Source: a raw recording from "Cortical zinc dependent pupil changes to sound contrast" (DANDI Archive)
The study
The authors play background sounds of equal mean level but low or high contrast (narrow or wide spread of sound levels) to awake head-fixed mice, image auditory cortex and film the pupil. They ask whether contrast changes pupil diameter and whether this depends on synaptic zinc, using the chelator ZX1, vehicle, and ZnT3 knockout mice.

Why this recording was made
It is one whole trial of many, not chosen for what it shows. Wild-type C57BL/6J female, 49 days old, no infusion. Right auditory cortex, two-photon, 5 frames/s, 170 frames, 0 to 33.8 s. Viral GCaMP6f (CaMKII promoter, mainly excitatory neurons) brightens as calcium rises with firing. Left: fluorescence. Right: dF/F against each pixel's 25th percentile in this clip, black -5.4%, white +276.4%; field-wide mottling can be depth shift. No sound 0-4 s; random chords at high contrast (40-70 dB) 4-14 s, low contrast (50-60 dB) 14-24 s; then no sound. The eye is not shown. Motion-corrected by the authors; smoothed over three frames, so brief events are blurred; borders cropped; scale not recorded.

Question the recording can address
Does fluorescence of cells in this field change during the trial, in which cells and when, and is any change related to sound onset, contrast switch or offset?

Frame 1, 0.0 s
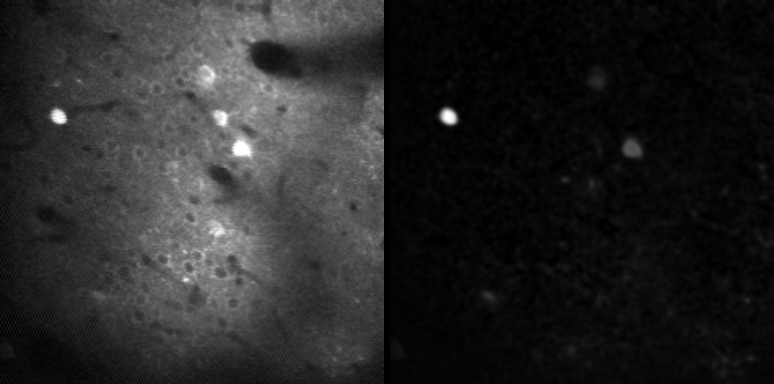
The system is a patch of awake mouse auditory cortex, where excitatory neurons sit in a dense neuropil of dendrites and axons threaded by blood vessels. GCaMP6f is normally kept out of the nucleus, so many neurons appear as dim rings. The larger dark gaps and streaks are vessels, which contain no indicator. When a neuron fires, calcium enters through voltage-gated channels and the indicator brightens within a fraction of a second, then dims more slowly as calcium is cleared. From other work, auditory cortical neurons adjust their gain to sound contrast, and zinc co-released with glutamate from ZnT3-loaded vesicles contributes to this. This untreated trial can show whether cells respond to sound onset, the contrast switch or offset, but not zinc's role or the pupil.

The animal is now in silence, and activity is sparse. One isolated neuron is already far above its own low level, near the top of the dF/F scale, so it is probably firing spontaneously or still clearing calcium from a recent burst. A second is moderately raised and a third faintly. The second is among the brightest in raw fluorescence, so much of its brightness is standing signal. Filled somata such as these may reflect high calcium or heavy indicator expression. Most other neurons and the neuropil are near baseline.

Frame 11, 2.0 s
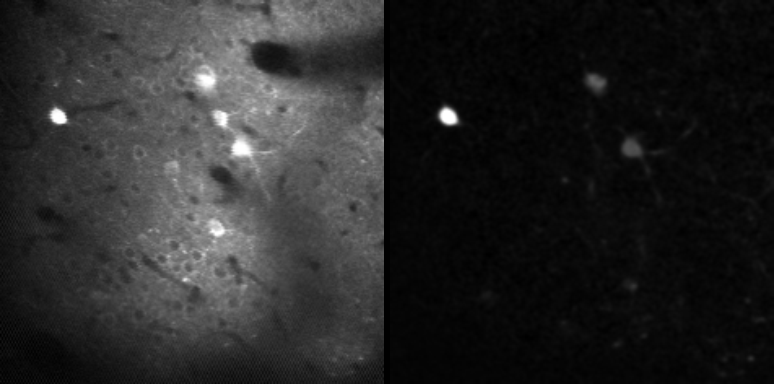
Spontaneous activity continues in a few neurons while the mouse is still in silence, so none of it can be a response to the chords. The isolated neuron stays near the top of the dF/F scale for the full two seconds. GCaMP6f usually fades noticeably in that time after a brief burst, so the cell is probably still firing rather than just clearing calcium.

The faintly raised neuron climbs over the first second and then holds, consistent with a run of spikes. Its soma also looks more filled, so a small depth shift may contribute.

The neuron with the strongest standing signal dims slightly until 1.6 s, then recovers by 2.0 s as thin processes, probably dendrites, light up from its soma. Back-propagating spikes opening dendritic calcium channels could do this. However, faint processes and puncta appear elsewhere at the same moment, so a depth shift bringing dendrites into the plane is also possible. Most other neurons remain near baseline.

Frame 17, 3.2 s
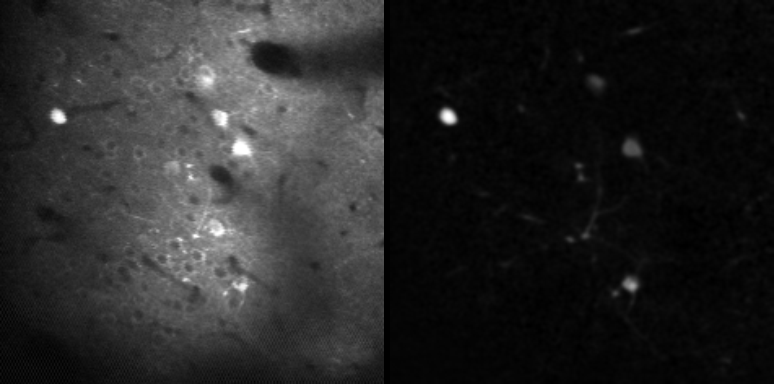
Neurons and fine processes are still changing in silence, so this activity precedes any influence of the chords. A fourth neuron, faint at 2.0 s, brightens by 2.4 s, sags slightly around 3.0 s and rises again by 3.2 s with short processes lit beside it. Two closely spaced spontaneous bursts could do this, with calcium spreading into its dendrites.

Elsewhere, a thin branched process and nearby puncta emerge from 2.8 s and strengthen by 3.2 s, far from any brightening soma. They could be an active dendrite or axon of a neuron outside the plane.

However, the dendrites of the strongly labelled neuron disappear by about 2.8 s while its soma barely changes, and the upper neuron dims and looks less filled. That combination strengthens the case for a depth shift moving structures in and out of focus, and it makes that upper neuron's earlier climb weaker evidence of spiking. The isolated neuron stays high, so its elevated calcium persists.

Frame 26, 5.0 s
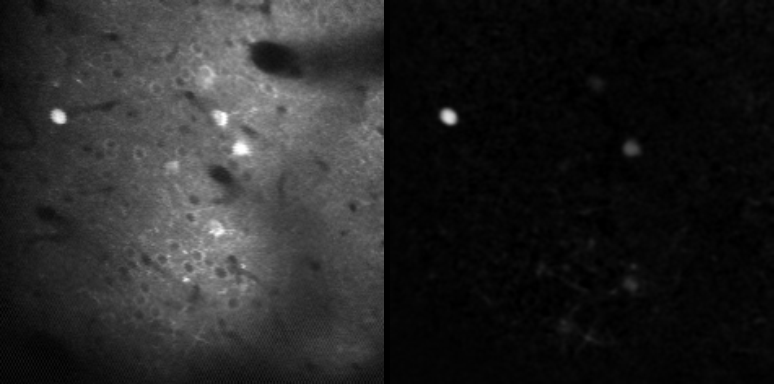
A fifth neuron fires a spontaneous burst just before the chords start. Its soma, only faint at 3.2 s, is bright by 3.6 s, with long dendrites radiating from it, probably because back-propagating spikes let calcium into them. A depth shift is a poor explanation, since the isolated and strongly labelled neurons stay nearly steady. The dendrites have almost faded by 4.0 s while the soma remains lit until about 4.4 s, as expected if thin branches clear calcium faster than the larger cell body.

The chords begin at 4.0 s, and the neuropil shows no common rise in their first second. The fourth neuron dims, a decline already under way before onset. Faint processes and puncta appear around and below it from 4.4 s. Among them one further soma starts to rise at about 4.6 s and is about 20% above its low level by 5.0 s. It could be driven by the sound, but a delay of 0.6 s is long for an onset response, and tissue beside it shifts slightly in depth over the same frames. So far there is no convincing onset response here, though smoothing could hide a weak, brief one.

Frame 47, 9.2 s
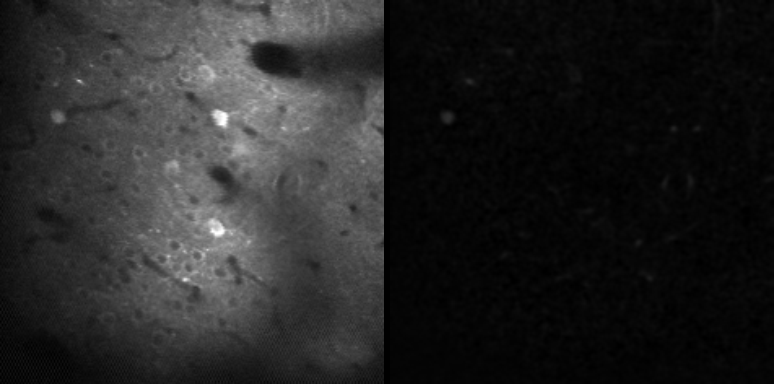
The active neurons lose their calcium signals during the high-contrast chords, and the tissue itself ends where it began, so most of this decline is calcium. The isolated neuron falls smoothly from near the top of the dF/F scale to about 35%, halving roughly every 1.4 s. That is slow for GCaMP6f after one burst, so its firing may taper. Its centre also stays bright longer than its rim, which suggests that its nucleus holds indicator and clears calcium slowly.

The strongly labelled neuron fades at nearly the same rate after 5.2 s, leaving a diffuse patch, and the upper and fourth neurons fade faster. A small depth shift blurs ring-shaped neurons and vessels at about 5 s, but they have recovered by 6.5 s while these somata keep dimming, so loss of focus cannot account for the lasting fall.

The soma that began to rise at 4.6 s reaches 40% by 5.4 s and 46% by 6.4 s with a process attached, then is almost gone by 8.0 s. Bursts during sound could do this, but one cell cannot establish a response. No common sound-related rise appears in the neuropil. The shared fall of four neurons could mean sound-related suppression, but two were already dimming before the chords.

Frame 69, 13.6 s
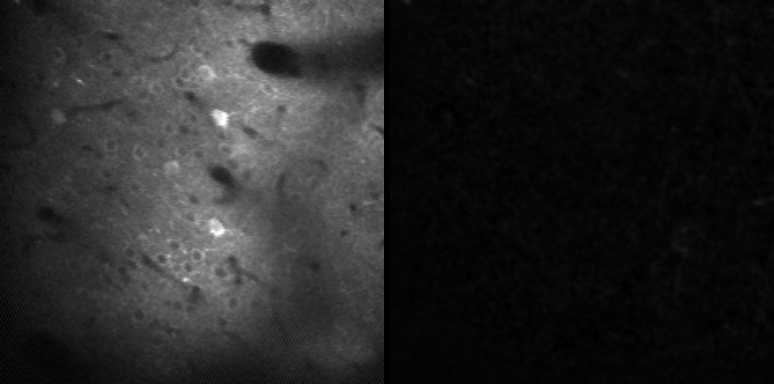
The imaged neurons settle into their quietest stretch yet while the high-contrast chords continue, so ongoing sound is not driving strong, sustained calcium signals here. The isolated neuron loses its remaining elevation, reaching its low level by about 12.8 to 13.6 s. The vessel beside it and nearby ring-shaped neurons stay equally sharp, so this last part of its fall, like the earlier part, is more likely tapering firing and calcium clearance than loss of focus.

The puncta and paired curved processes faintly lit at 9.2 s are gone by 10.0 s. Later flickers, including a short process near the isolated neuron at 12.8 s, are too small and brief to interpret. The two brightest somata remain bright in raw fluorescence but flat in dF/F, consistent with heavy indicator expression.

Auditory cortex often responds sparsely and adapts to continuing sound, but weak responses could be hidden on this wide dF/F scale.

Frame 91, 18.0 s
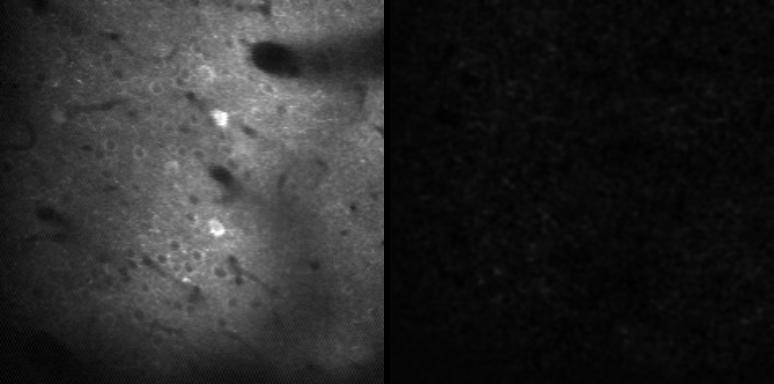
The imaged neurons stay quiet as the chords switch from high to low contrast at 14.0 s: no soma brightens strongly, and the previously active isolated neuron remains at its low level.

The clearest local change is a punctum much smaller than a soma, beside the ring-shaped cluster at the end of an oblique vessel. It was dark through the high-contrast chords, brightens at 14.4 to 14.6 s, is strongest at 16.4 s and flickers again near 17.6 s. It could be a dendrite or bouton taking up calcium, and its first flash follows the switch by about half a second. However, nearby tissue shifts slightly at 14.2 s, and one small structure in one trial is weak evidence of a switch response.

Of the two brightest somata, the one beside the cluster shows a faint rim of raised dF/F from about 15.6 to 16.8 s. A few spikes or a slight focus change could cause this.

Raw fluorescence rises about 2 to 3% across most of the field between 16 and 18 s, while weak mottling spreads and some ring-shaped neurons become less distinct. A slight focal shift probably contributes, though weak neuropil activity is possible. Gain adaptation, known from other work, can alter spiking without a population-wide calcium step, so this quiet neither shows nor excludes it.

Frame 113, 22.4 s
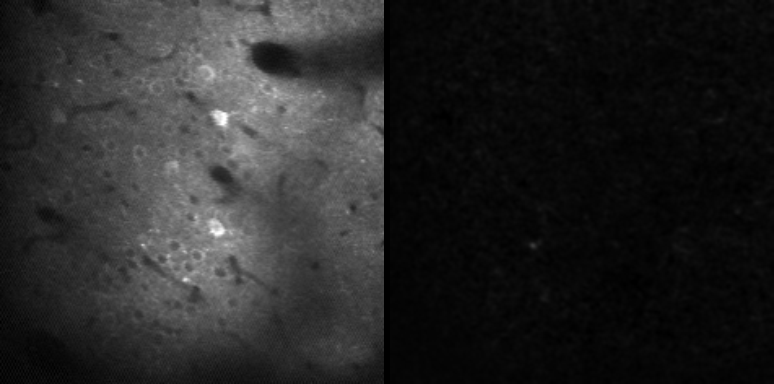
The imaged neurons remain quiet through most of the low-contrast chords, with no soma clearly rising in dF/F and no lasting shared change in the neuropil. The weak mottling at 18.0 s is gone by 18.8 s, as ring-shaped neurons and vessel edges become more distinct again. That quick reversal supports a brief focal shift rather than widespread activity.

The one clear local change is the return of the small punctum beside the ring-shaped cluster that flickered after the switch. It is barely raised at 21.6 s and clear by 22.2 to 22.4 s, when a bright spot also appears there in raw fluorescence. The vessel and rings around it stay steady this time, so a focus change is a weaker explanation, and it is probably a dendrite or axonal bouton taking up calcium again. Coming more than seven seconds after the switch, this flash is not switch-locked, which also weakens a switch reading of the earlier ones.

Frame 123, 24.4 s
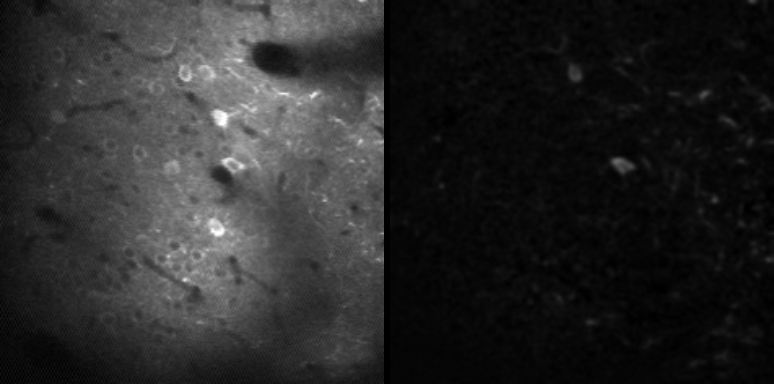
Two neurons and many fine processes brighten together just after the chords end, the first widespread change in this trial close to a sound transition. Until then the field is quiet: the small punctum fades by about 22.8 s, and only faint processes flicker by 23.8 s. A soma beside the short vessel is barely raised at 24.0 s, when sound stops. By 24.4 s it is a distinct ring, joined by a soma next to the upper neuron of the opening seconds and by scattered short processes, mostly on the side away from the quiet, ring-rich tissue. The previously active isolated, strongly labelled and upper neurons stay low.

Offset-driven firing could do this, as some auditory cortical neurons respond when sound ends (PMC13725235). The soma's faint signal at 24.0 s need not precede offset, because smoothing mixes in the next frame.

However, small dark outlines beside the brightening soma disappear at the same moment, and several rings and bright puncta by the oblique vessel weaken, so a depth shift, perhaps from the mouse moving, probably contributes. Subtle body movements can themselves be triggered by sound in mice (PMC13326863). One trial cannot separate these, or exclude spontaneous activity.

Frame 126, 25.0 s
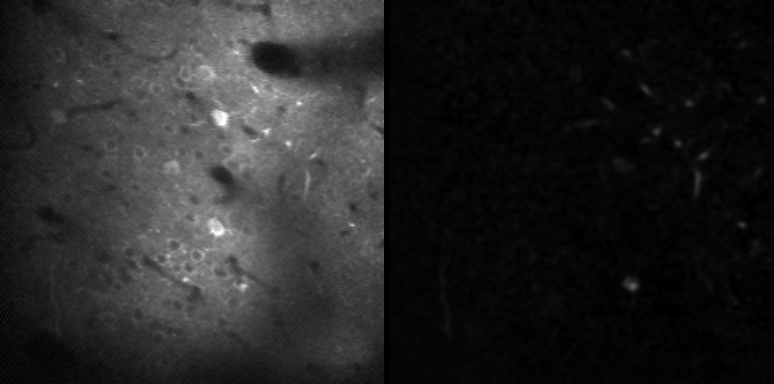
The neurons that brightened around sound offset lose their signal almost at once, and brief firing and a changing depth of view both remain possible. The soma beside the short vessel drops from a distinct ring to a faint trace between 24.4 and 25.0 s, halving in about 0.3 s, and its neighbour near the upper neuron fades with it. GCaMP6f can decay this fast after a few spikes. But the small dark outlines beside the soma also reappear by 24.8 s, while one set of fine processes gives way to another, so the tissue moved and is returning there.

The compact soma beside the ring-shaped cluster is better evidence of firing. It is the fourth neuron, active in silence before the chords and dark since; it starts to rise at 24.6 s and is about 60% above its low level by 25.0 s. The rings and vessels around it hold steady, so calcium probably rose, about half a second after sound ended. Its earlier activity in silence means this could be chance. A long thin process, probably a dendrite or axon, also appears in the distant quiet tissue, where focus is less certain.

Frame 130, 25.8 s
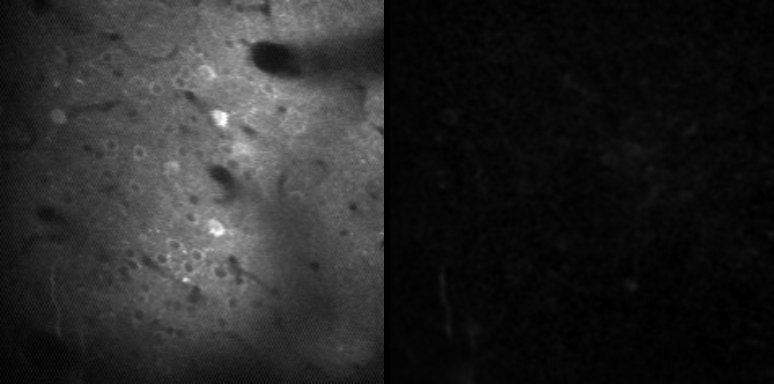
The neurons and neuropil return to near baseline within two seconds of sound offset, so no lasting offset response appears in this field. The fine processes and puncta fade together, weaker by 25.2 s and almost gone by 25.4 s. GCaMP6f in thin dendrites or axons could dim this fast after brief firing, but a shared disappearance alongside the shift noted earlier also fits structures leaving the focal plane.

The compact fourth neuron beside the ring-shaped cluster fades more gradually, leaving a trace at 25.8 s. That slower tail, while the tissue around it holds still, suits calcium clearance after a short burst.

The long thin process instead strengthens until about 25.6 s and persists, so it is either active independently or better centred in focus. By 25.8 s the isolated neuron, silent since the high-contrast chords, gains a faint dF/F rim of about 10% as weak mottling returns and new rings emerge elsewhere, so a focal shift is the likelier explanation for now.

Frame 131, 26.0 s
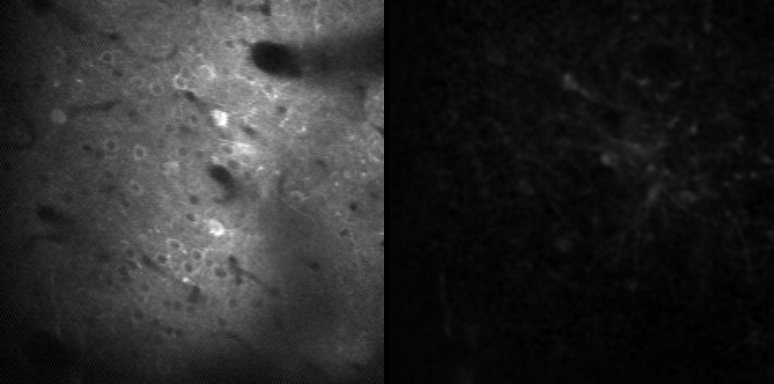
Fine processes, several neurons and the surrounding neuropil brighten abruptly two seconds after sound offset, ending the brief return to baseline. Within one or two frame intervals raw fluorescence rises about 10% across the central and upper tissue but hardly at all around the ring-rich cluster. An upper soma gains a ring of signal with a process running from it, puncta light up, and branches radiate from a spot beside the faint central patch left by the strongly labelled neuron. No bright soma sits at that hub, so it could be the dendritic tree of a neuron just outside the plane, filled with calcium by back-propagating spikes.

Focus probably contributes heavily, however. The long thin process fades over the same interval, a faint ring-like outline near the patch disappears, and sharp processes emerge in raw fluorescence, while the two brightest somata barely change. Synchronous firing could light many branches and the diffuse neuropil this quickly, but would not explain the structures lost at the same time. With no sound transition now, this resurgence shows that such brightenings can occur without one, so timing alone cannot tie the event at 24.4 s to offset.

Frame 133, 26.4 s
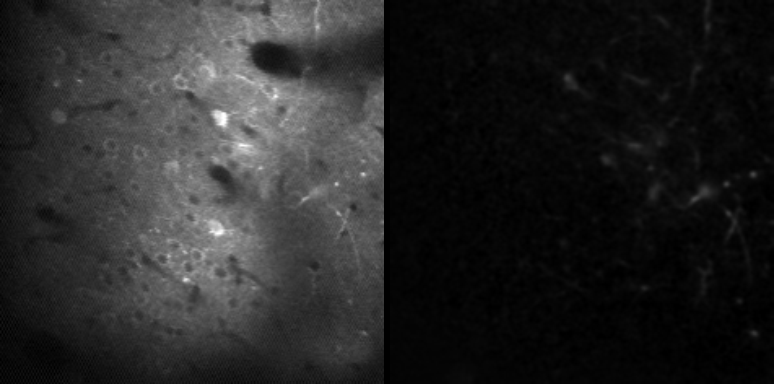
Different fine processes replace those lit at 26.0 s, so the tissue is probably still moving through focus, whatever activity accompanies it. The branches radiating from the hub beside the central patch fade to a compact smudge by 26.4 s. Over the same two frames, a tapered process, a branched, curving process and a few round puncta sharpen nearby, also in raw fluorescence. These are probably dendrites, with the puncta being boutons or dendrites cut end-on. The long thin process in the distant quiet tissue is lost by 26.2 s. This swap weakens the idea that the radiating branches were one calcium-filled dendritic tree.

The upper soma brightens slightly at 26.2 s, then loses its attached process while its body stays raised. Fast clearance in a thin branch could do this, but so could refocusing. The two brightest somata and the ring-shaped cluster change little, so the shift may be uneven across the field. Movement could also bring arousal-related firing, which these frames cannot separate.

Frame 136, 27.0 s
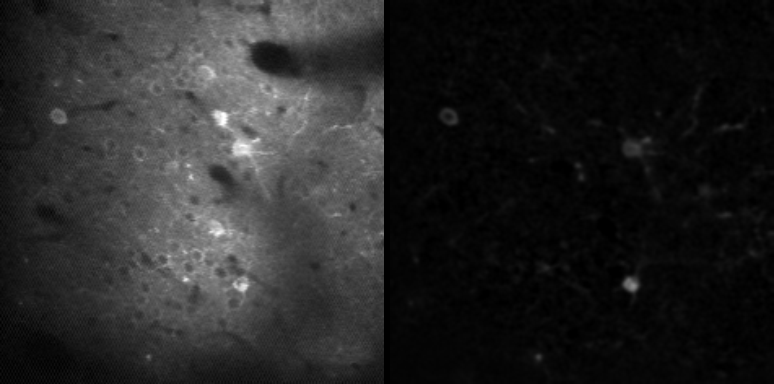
Three neurons active in the opening seconds brighten again while the previous processes disappear, so calcium signals and changing focus remain mixed. The tapered and curving processes fade by 26.8 s. The compact fourth neuron beside the ring-shaped cluster, nearly dark at 26.6 s, rises steeply from 26.8 s and is the brightest in dF/F by 27.0 s, with a short process attached. That rise suits GCaMP6f after a burst, making this a strong candidate for renewed firing, though the dark gaps beside it also change shape.

In the central patch, streaks give way to the filled soma of the strongly labelled neuron with radiating dendrites, also in raw fluorescence. The isolated neuron, at the end of its vessel, changes from a dim disc to a bright ring. Its centre does not darken but brightens more slowly than its rim, so calcium is probably rising in its cytoplasm ahead of its nucleus, although a plane nearer its middle could sharpen the ring.

The two brightest somata stay steady. Three seconds after offset, this is not a clear sound response.

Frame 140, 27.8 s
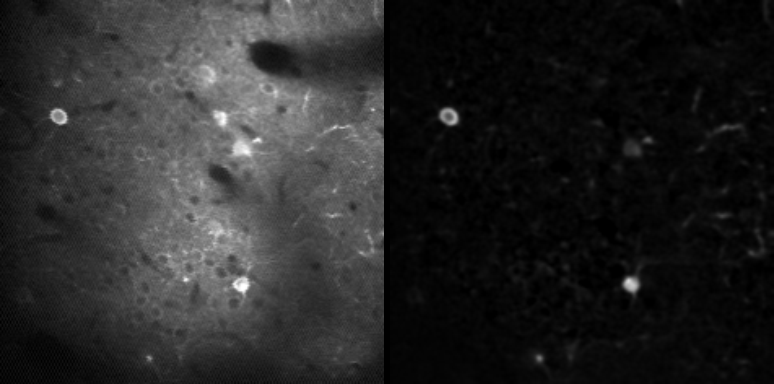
The isolated neuron at the end of the distant vessel is probably firing again. Its rim brightens from about 40% to 150% dF/F between 27.0 and 27.8 s, pausing near 27.4 s and climbing most steeply in the last step, in raw fluorescence too. Its outline hardly changes and its darker nucleus also brightens, only less, so a calcium rise is likelier than a focus change, though better centring could still add to it. A climb of nearly a second suits repeated spikes better than one brief burst.

The compact fourth neuron dips slightly at 27.4 s, then climbs higher by 27.8 s, consistent with continued firing. The strongly labelled neuron instead dims after 27.2 s, and its long dendrite is almost gone by 27.6 s. Faster clearance in a thin branch fits, but the plane is still shifting: nearby puncta vanish as new processes sharpen in the distant quiet tissue. These mixed changes, more than three seconds after offset, show no shared sound response.

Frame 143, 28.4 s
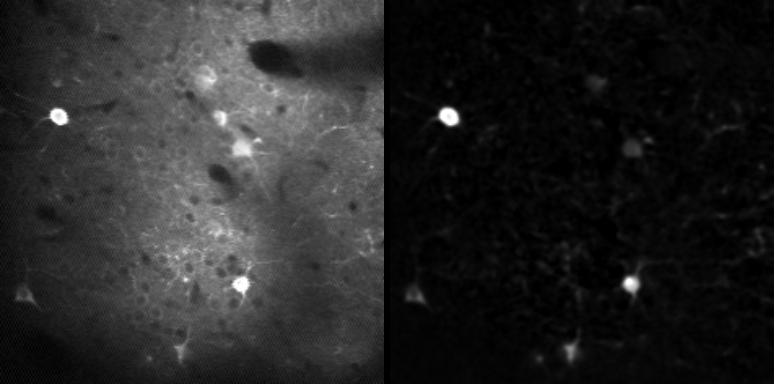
The isolated neuron is probably still firing, and calcium now appears to be rising in its dendrites and nucleus too. Its rim brightens through every frame to the top of the dF/F scale, and thin processes become visible from 28.0 s. Its nucleus lags behind the rim and then fills in by 28.4 s. In other neurons cytoplasmic calcium rises spread into the nucleus (PMC1950097), and the cell's steady outline fits that better than a plane moving toward its edge, though light from the very bright cytoplasm adds to it and the display saturates.

Two further neurons emerge. A triangular, probably pyramidal soma is only a faint smudge at 27.8 s, gains a clear rim by 28.2 s, then levels off. An angular soma with an ascending process brightens more gradually. The upper neuron of the opening seconds also climbs, to about 35% by 28.4 s. Bursts could explain all three, but nearby puncta and the processes in the distant quiet tissue fade together, and the plane is now far from its usual position, so changing focus probably contributes.

The compact fourth neuron stays high. More than four seconds after offset, sound is an unlikely direct trigger.

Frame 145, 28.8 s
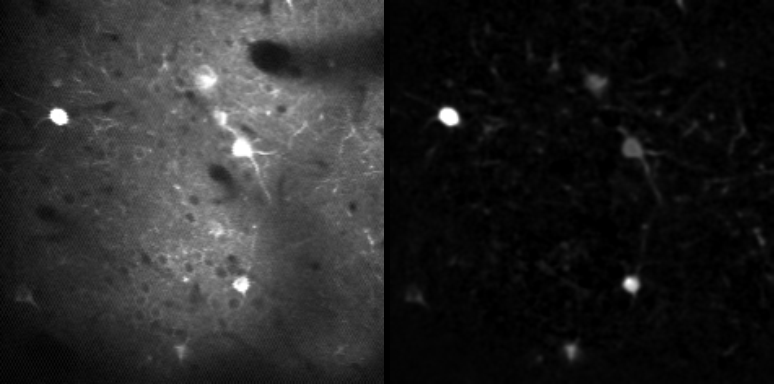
The strongly labelled neuron and the upper neuron brighten together, probably through a mixture of calcium rise and a shifting focal plane. From 28.6 s a long, tapering dendrite and a shorter side branch sharpen from the strongly labelled soma, whose dF/F doubles from about 42% at 28.2 s to 84% at 28.8 s. The upper neuron doubles over 0.4 s to about 70%. Back-propagating spikes could light the dendrites, but a bright structure touching the soma fades over the same frames.

Other neurons support a focal shift. The triangular soma drops to a faint trace, the angular soma dims slightly and loses its ascending process, and puncta by the ring-shaped cluster fade as different processes appear elsewhere. Rapid calcium clearance could explain the dimming, but not this exchange of structures.

The isolated neuron stays at the top of the scale, its nucleus now as bright as its rim. Its calcium probably remains high in both compartments. The compact fourth neuron also stays raised.

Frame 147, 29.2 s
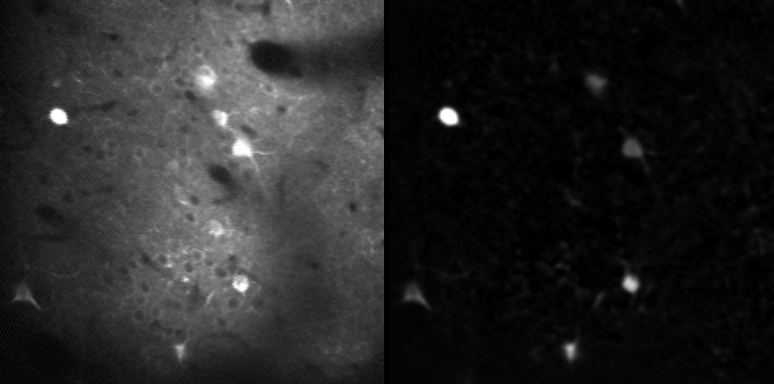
The tissue swings back through focus, while the isolated and compact neurons keep high calcium. The fine processes in the distant quiet tissue fade through 29.0 s and are nearly gone by 29.2 s. The strongly labelled neuron loses most of its long dendrite but its soma barely changes, supporting a depth shift as a source of that dendrite's appearance. Rapid calcium clearance in thin branches could contribute, but ring-shaped neurons and a short process near their cluster sharpen at the same time.

The triangular neuron regains a clear outline with tapering basal processes, and the angular soma brightens again. Fading and returning within a second suggests that both moved out of focus and back. Each now exceeds its earlier level as the tissue nears its usual plane, so some calcium rise probably lies beneath this.

The isolated neuron stays at the top of the scale with its nucleus still filled, despite this reversal, which favours sustained calcium over edge-cutting. The compact fourth neuron and the upper neuron also remain raised.

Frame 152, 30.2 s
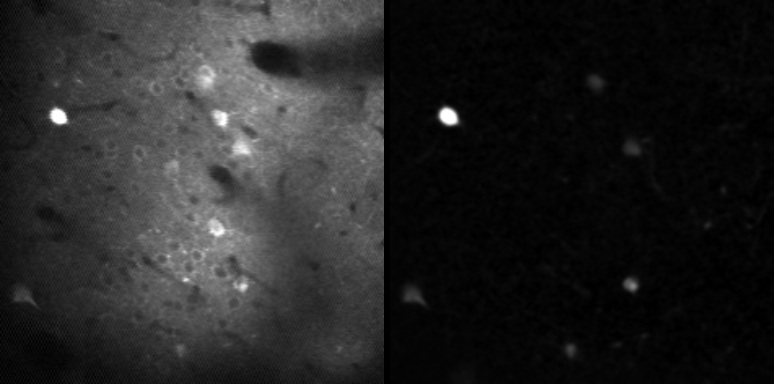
Most of the raised neurons dim together once the tissue is nearly back in its usual plane, so calcium clearance now explains much of the fall, while the isolated neuron keeps its high calcium. The angular soma drops from about 145% to 50% between 29.2 and 30.2 s, the triangular soma dims more modestly after a peak near 29.4 s, and the strongly labelled and upper neurons fall to about 40%. These smooth declines have half-times of about 0.6 to 1.2 s, comparable with the decays at the start of the trial. Ring-shaped neurons and vessel segments still sharpen over the first half of this second, and fine processes beside the triangular soma appear at 29.4 s and are nearly gone by 30.2 s, so focus adds to the early part.

The compact fourth neuron also falls steadily to about 100%. That so many somata remain raised with the plane almost restored means their calcium really had risen.

The isolated neuron stays at the top of the scale, its outline unchanged, which strengthens the case for sustained firing, although saturation could hide a small decline. At more than six seconds after offset, this does not look sound-locked.

